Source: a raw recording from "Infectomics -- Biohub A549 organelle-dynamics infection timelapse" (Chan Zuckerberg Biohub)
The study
The archive films live A549 human lung adenocarcinoma cells carrying fluorescent reporters on Mantis, a correlative label-free and light-sheet microscope, with or without virus. With this marker there are 45 fields of dengue virus at MOI 5 (five wells) and 9 uninfected fields (one well).

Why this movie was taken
It is one of many fields in a systematic collection on organelle dynamics during infection; it was not chosen for what it shows and may be uneventful. These cells received dengue virus, MOI 5. Left panel: green, G3BP1, a cytosolic protein that gathers in stress granules; magenta, pAL40, a viral infection reporter. The record does not detail pAL40; from general knowledge, flavivirus sensors of this kind are anchored in the endoplasmic reticulum and move into the nucleus when cut by the viral protease. Right panel: label-free phase of the same field, one plane. 67 frames, 30 min apart, 5 to 38 h after infection (taking the archive's 'hours post perturbation' as the first frame); 0.227 µm per pixel. Fluorescence is a projection that may not span the cells' depth, at gamma 0.7 and fixed contrast; the brightest parts can saturate. Bleaching, drift and focus are uncorrected. Fields of one well can overlap.

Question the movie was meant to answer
Over this period, do the distributions of G3BP1 and the infection reporter, and the cells' shape, change after dengue virus is added, and if so when and in which cells?

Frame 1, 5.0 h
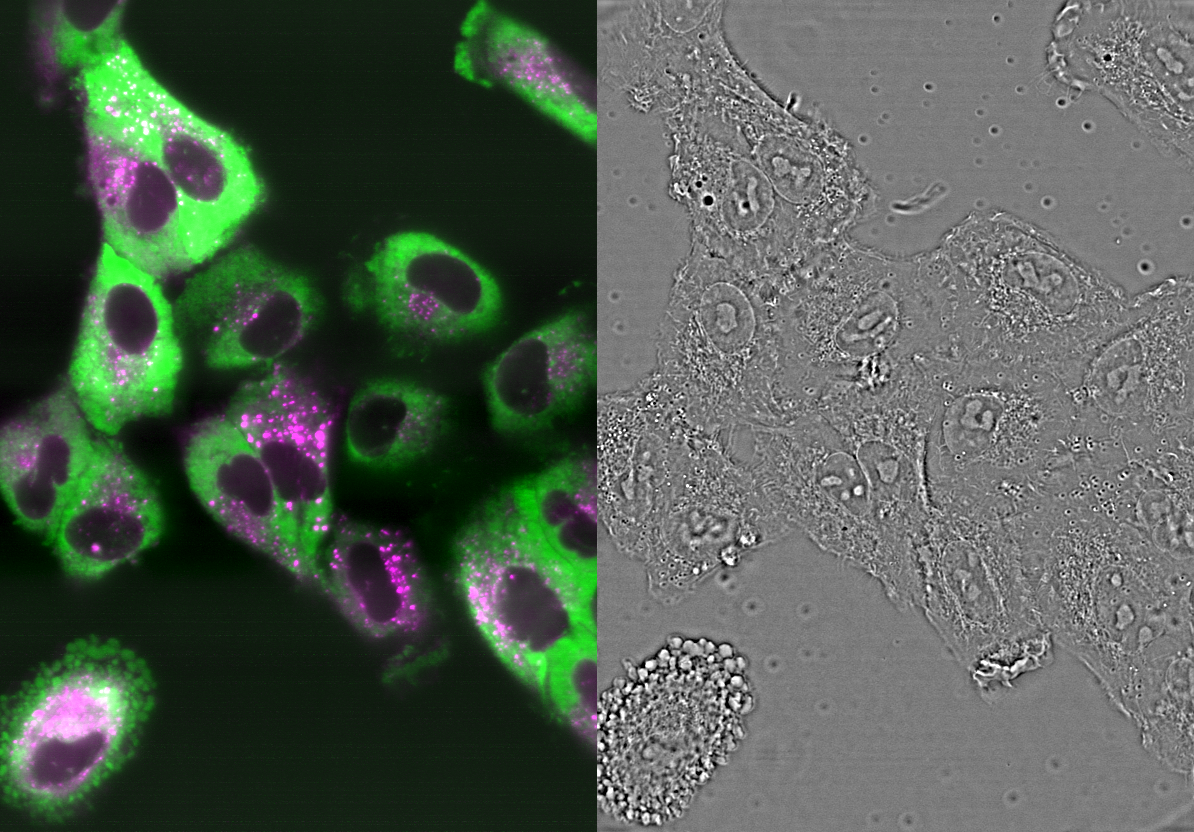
These A549 lung epithelial cells meet dengue as an RNA virus that enters by endocytosis, translates its genome on the ER and builds replication sites in ER membranes. Double-stranded viral RNA can activate PKR, which stalls translation, and G3BP1 then condenses with the stalled mRNAs into stress granules. In other work, flaviviruses often suppress this response, so infection need not produce granules. If pAL40 works like related sensors, cutting by the viral protease would release it from the ER into the nucleus.

At 5 h neither response is evident. G3BP1 is spread through the cytosol and excluded from nuclei, at levels that differ widely between cells, probably through uneven reporter expression. A dimmer pool of pAL40 spreads through the cytoplasm and outlines the nuclear envelope in many cells, as an ER-anchored, uncut reporter should, and the nuclei inside stay dim, with faint specks in a few. The brightest pAL40 is in perinuclear puncta, which may be reporter in lysosomes or aggregates. In the brightest upper cell they coincide with strong G3BP1, which alone does not show stress granules.

Most cells are flat and attached, with distinct nucleoli. One isolated cell is covered in blebs with concentrated perinuclear pAL40; it is probably stressed or dying, too early to blame confidently on viral replication.

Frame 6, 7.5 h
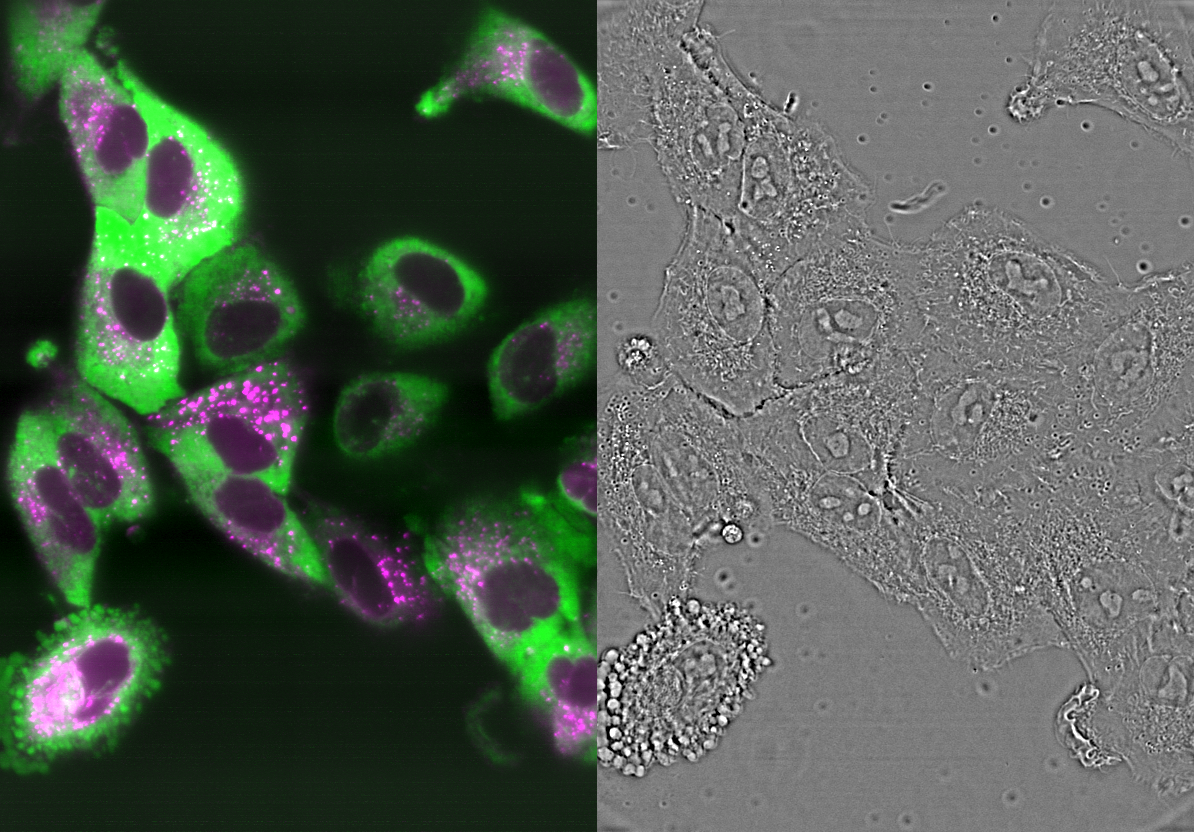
The isolated blebbing cell is still alive and mechanically active. By 5.5 h it had withdrawn most of its blebs and was bordered by ruffles and fine fibres, at 6.0 h blebs clustered at one pole, and from 6.5 h they covered it again. This reversal weakens my earlier reading that it was dying. Cycles like this usually reflect actomyosin pressure pushing membrane off the cortex, followed by cortical repair. G3BP1 fills the blebs while pAL40 stays near the indented nucleus, as expected if cytosol flows in and organelles are held back. Whether virus drives it is unknown.

The neighbours crawl and rearrange: one lower cell extends a G3BP1-filled process toward the blebbing cell, and edges elsewhere ruffle. Their pAL40 puncta shift and spread within the cytoplasm, but nuclei stay dim, giving no convincing sign of protease cleavage. G3BP1 remains diffuse, and the bright dots in strong expressers still coincide with pAL40, so there is no clear stress granule response by 7.5 h.

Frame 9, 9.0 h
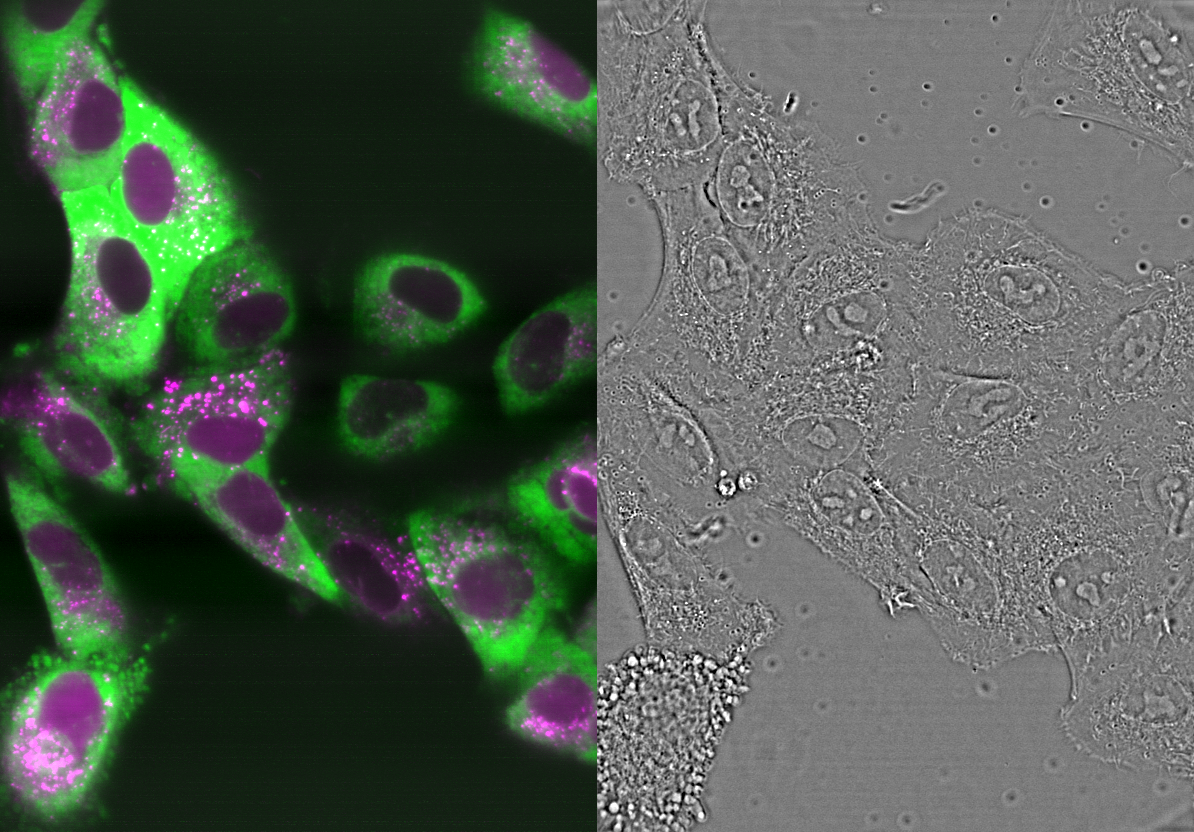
PAL40 now appears to be entering the nuclei of a few cells, the first hint of viral protease activity. In the upper strong G3BP1 expresser, the nucleus brightens evenly from 8.0 to 9.0 h, while the nucleus of the equally strong expresser touching it stays dark. Nuclear signal also rises in the cell with the coarsest puncta and in the blebbing cell. That difference between neighbours argues against a field-wide intensity change and fits cells reaching detectable cleavage at different times. The rise is still modest, and cytoplasmic puncta persist, so later frames must confirm it.

G3BP1 stays diffuse in these cells, with no new granules separate from pAL40.

The blebbing cell completed another cycle: it had spread and largely cleared its blebs by 8.0 h, then was covered again by 9.0 h. Its neighbour's process touched it at 8.0 h as that neighbour slid away from its partner. The upper isolated cell drew in its trailing process by 9.0 h, ordinary crawling rather than an evident viral effect.

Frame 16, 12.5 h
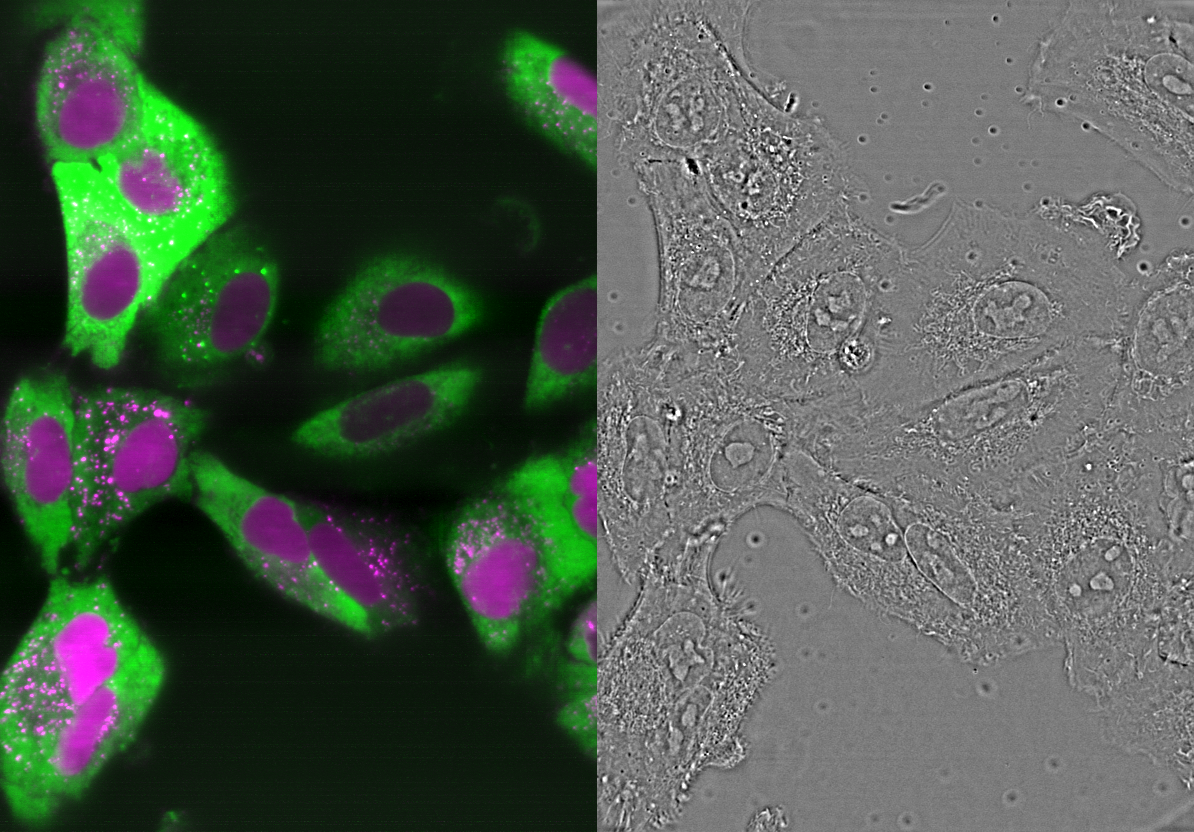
Viral protease activity is probably now detectable in most of these cells, because pAL40 keeps building up in their nuclei. The rise noted at 9 h was sustained: in the strong expresser whose nucleus was still dark, pAL40 climbs gradually from about 9.5 h and by 12.0 to 12.5 h matches what its partner had at 9 h, a lag of about 3 h. The rim of pAL40 around these nuclei fades into the filling nucleoplasm, as expected if an ER-anchored pool is being cut. The formerly blebbing cell has the brightest nucleus, while the slender central cell remains dim. This staggering fits cell-to-cell differences in infection timing or reporter level. Nuclei in three uninfected fields stay dark at this time, which favours a virus-dependent cause. Cytoplasmic puncta persist, so that pool may not be cleavable.

The first candidate stress granules appear in one modest G3BP1 expresser: its cytosol is diffuse through 11.5 h, then holds discrete G3BP1 foci lacking matching pAL40 at 12.0 and 12.5 h. Stalled translation, perhaps through PKR, could explain them.

The blebbing cell flattened by 10 h, and its neighbour slid against it; the paired nuclei probably reflect overlap, though fusion cannot be excluded. In the upper strong expresser, the nucleus becomes ragged at 12.5 h, perhaps indented by crowded organelles.

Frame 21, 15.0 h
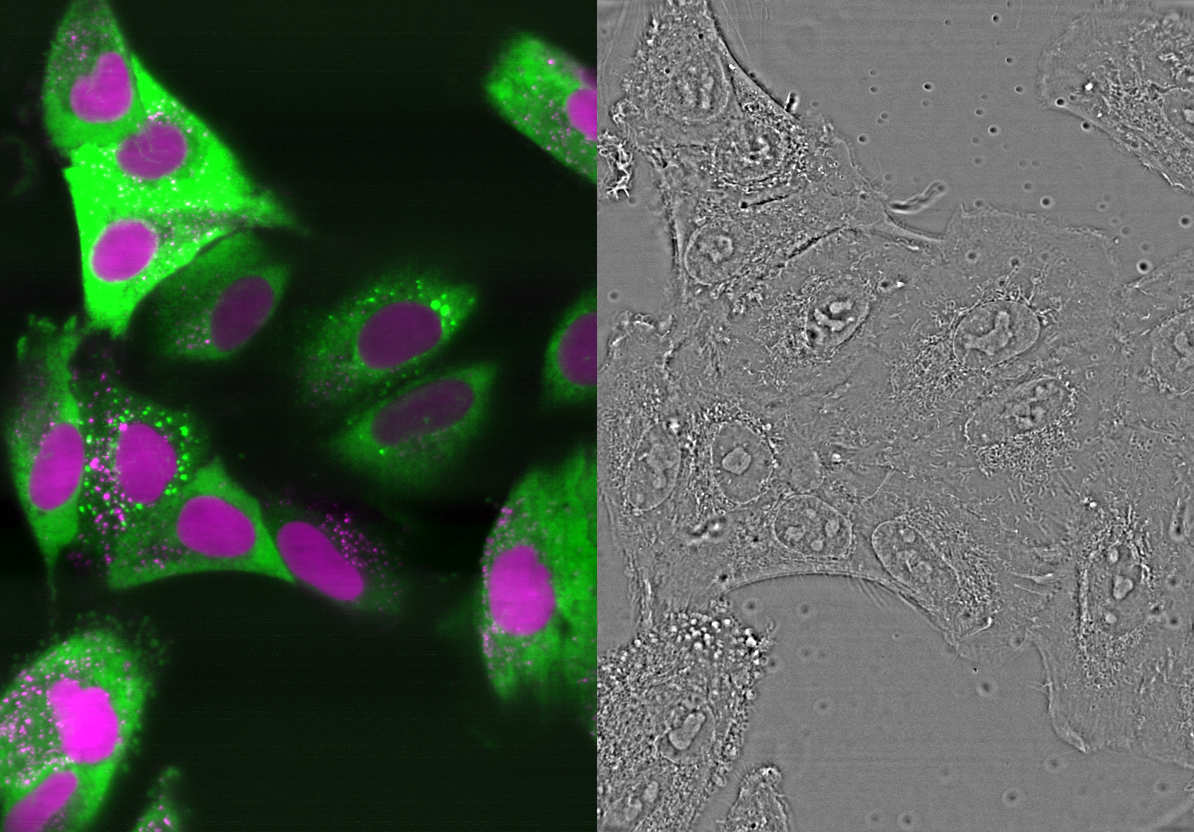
Stress granules are now forming and dissolving in several cells at different times, suggesting brief translational stalls in individual cells. In the first cell, the G3BP1 foci persist at 13.0 h, fade by 13.5 h and are gone at 14.0 h. The slender cell has a few from 13.5 to 14.5 h, the coarse-puncta cell gains many from 14.5 h, and its upper central neighbour fills with them between 14.5 and 15.0 h. This reversibility favours true granules over aggregates. In hepatitis C-infected cells, PKR stalls translation and GADD34 restores it, driving granule cycles; a similar loop is possible here.

The slender cell makes granules despite its dim nuclear pAL40, so they do not simply track reporter release. The strong expressers show none distinct from pAL40, though bright diffuse G3BP1 could hide them.

The lower-left cell blebs at 13.0 h, smooths, then blebs again by 15.0 h; its paired nuclei have moved apart, which weakens fusion. The ragged nucleus has regained an oval outline, so its distortion was reversible.

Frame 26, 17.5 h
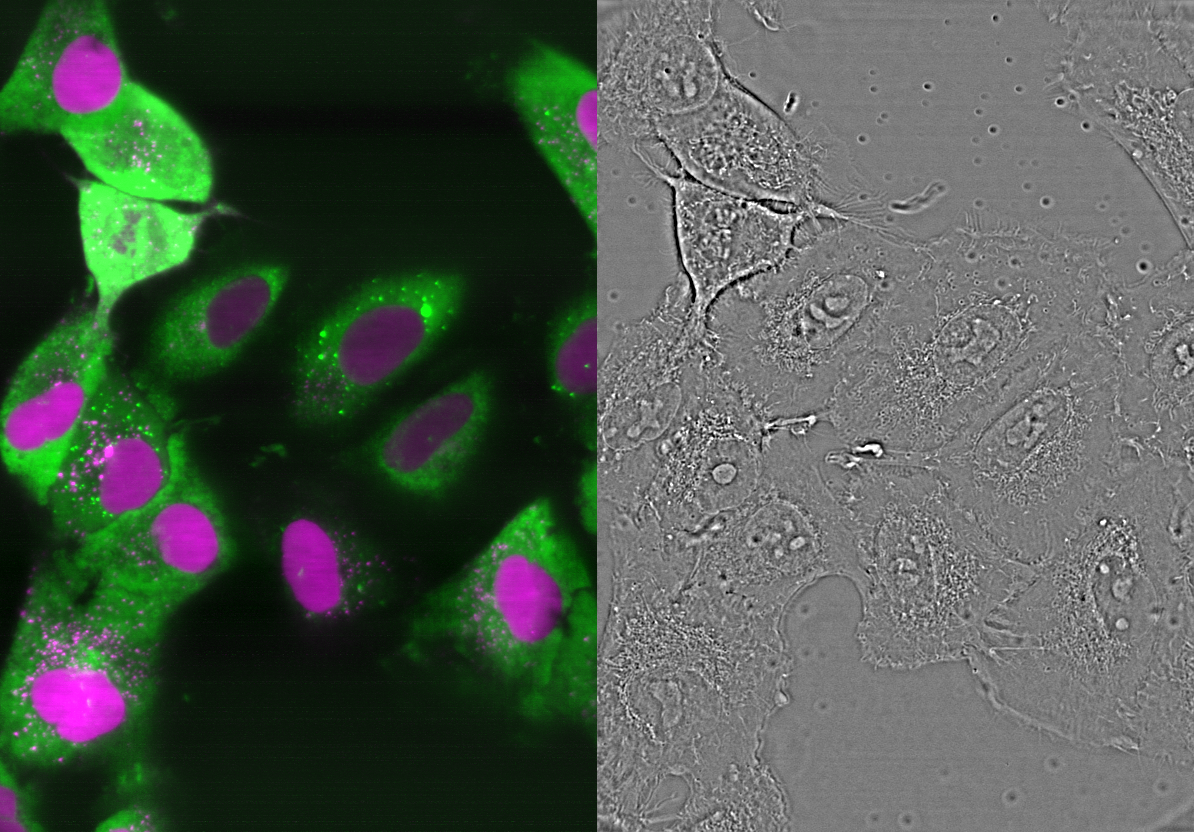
The two strong G3BP1 expressers have probably entered mitosis together. Through 17.0 h both are spread, with pAL40-filled nuclei. At 17.5 h they have contracted, leaving thin retraction fibres, and their nuclear pAL40 has mixed with the cytosol while G3BP1 enters the former nuclear space. In the lower cell, irregular bodies exclude G3BP1, as condensed chromosomes would after nuclear envelope breakdown. Near-synchrony suggests sister cells, though that is a guess. Both cells keep their fluorescence, which argues against lysis, but death with nuclear leakage remains possible. Their loss of nuclear pAL40 therefore need not mean less protease activity.

Stress granules continue to cycle out of step. The lower-left cell stops blebbing by 15.5 h, fills with large G3BP1 foci at 16.0 to 16.5 h, and clears most by 17.0 h as it spreads. The coarse-puncta cell largely loses its granules by 16.0 to 16.5 h, then regains some. Its upper central neighbour keeps granules throughout, with a few enlarging, perhaps by fusion, suggesting a longer stall.

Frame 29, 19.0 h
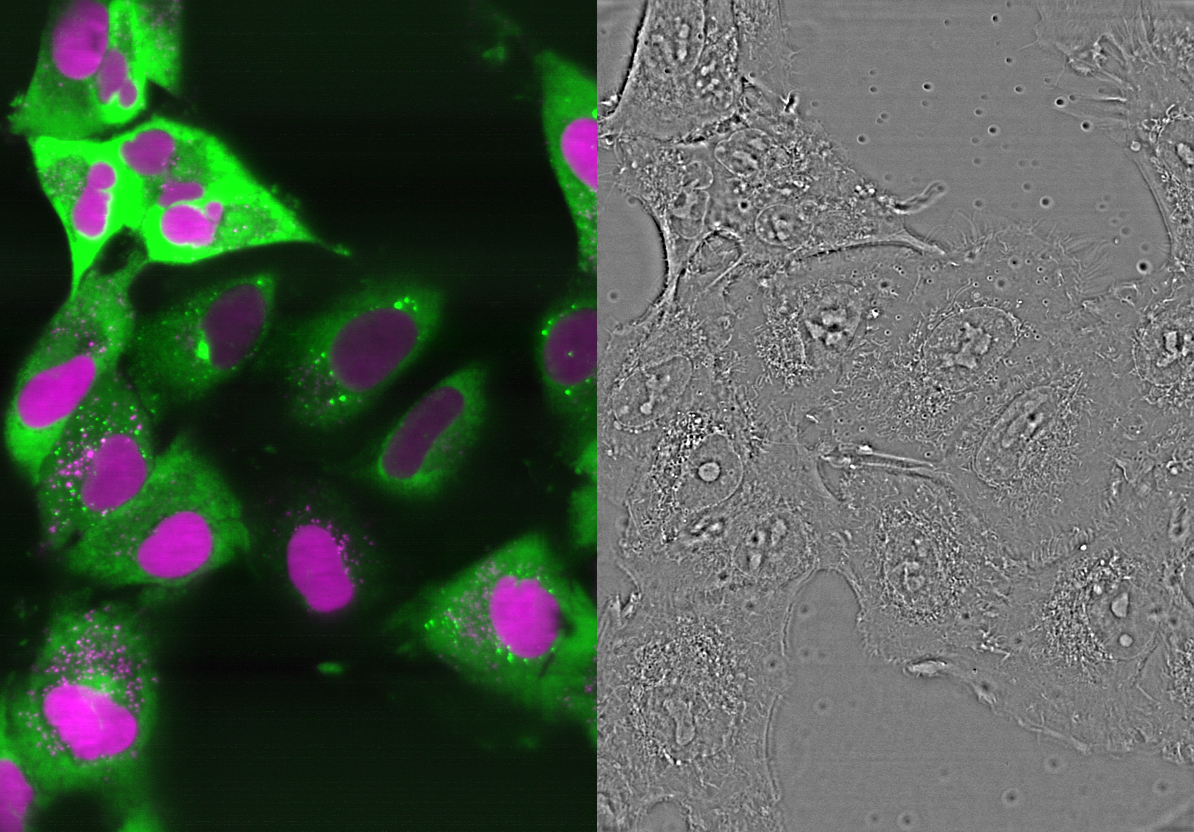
Both strong G3BP1 expressers have completed mitosis, confirming the earlier reading over death with nuclear leakage. The lower cell has cleaved into two blebbing daughters by 18.0 h; the upper is still undivided then but has two daughters by 18.5 h, one beside the top neighbour. All four spread quickly, so infection has not blocked division here. pAL40 refills their nuclei within about 30 min as envelopes re-form, probably by re-import of fragment already cut, so this is not evidence of new protease activity. By 19.0 h the nuclei are lobed, and one daughter seems to have a separate second nuclear body. Uneven envelope reassembly or missegregation could explain this; viral involvement is unknown.

Stress granule cycling continues. The modest expresser just below the daughters builds a large G3BP1 body against its nucleus from 18.0 h, with small foci, perhaps coalesced granules. Its upper central neighbour keeps a few foci, and the broad lower-right cell gains some by 19.0 h, despite its already strong nuclear pAL40.

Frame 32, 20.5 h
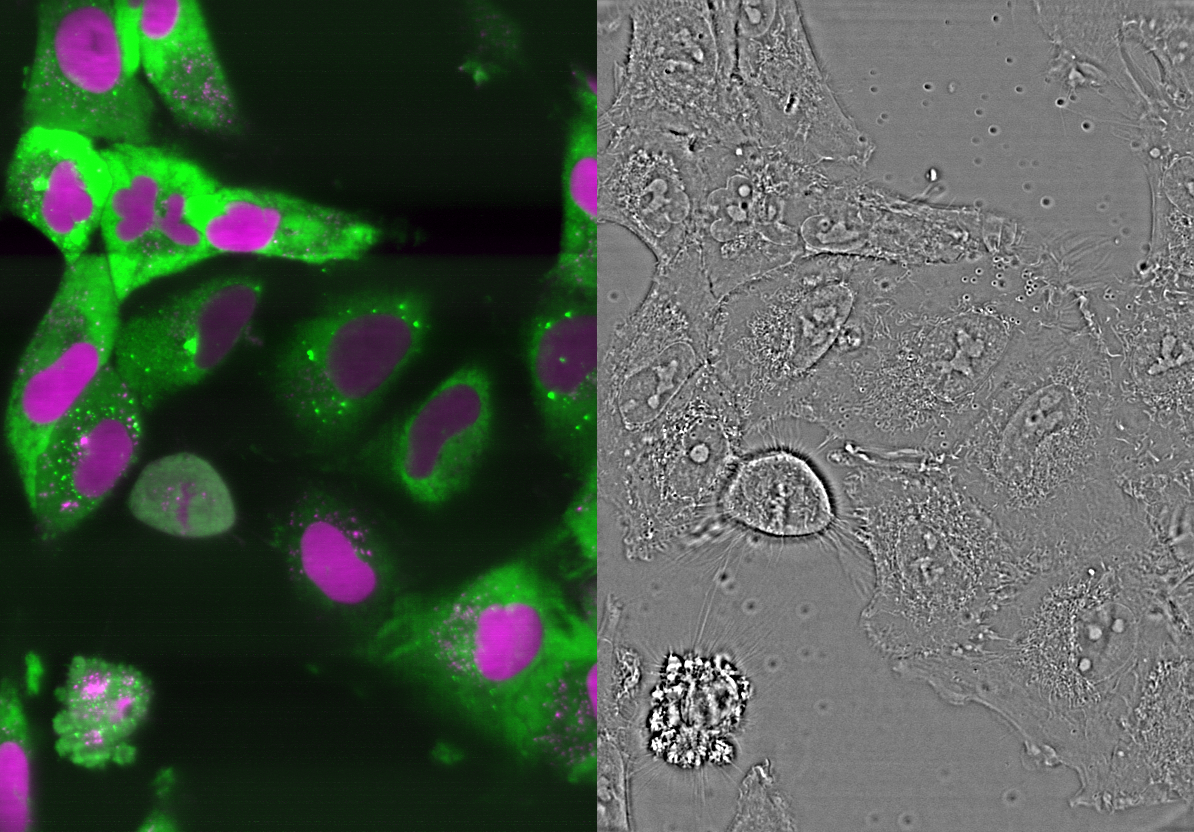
Another infected-reporter cell has entered mitosis, so division continues alongside probable protease activity. The cell beside the coarse-puncta cell is still spread at 20.0 h with pAL40 in its nucleus. By 20.5 h it has rounded on retraction fibres and aligned its chromosomes in a metaphase plate, while much of its pAL40 has mixed into the cytosol, as nuclear envelope breakdown allows. Some pAL40 remains along the plate, perhaps bound to chromosomes.

The lower-left cell is still flat at 19.5 h, contracts and blebs violently by 20.0 h, then shrinks further as its nuclear pAL40 becomes several irregular bodies. Nuclear fragmentation in apoptosis is plausible, but it recovered from earlier blebbing, so death is unconfirmed.

One daughter's nuclear lobe merges into a nearly oval outline, whereas the middle daughter keeps two nuclear bodies. The left daughter gains G3BP1 foci and a larger body by 20.0 h, so strong expressers can form them. The coarse-puncta cell's granules increase, while the broad lower-right cell loses most of its own.

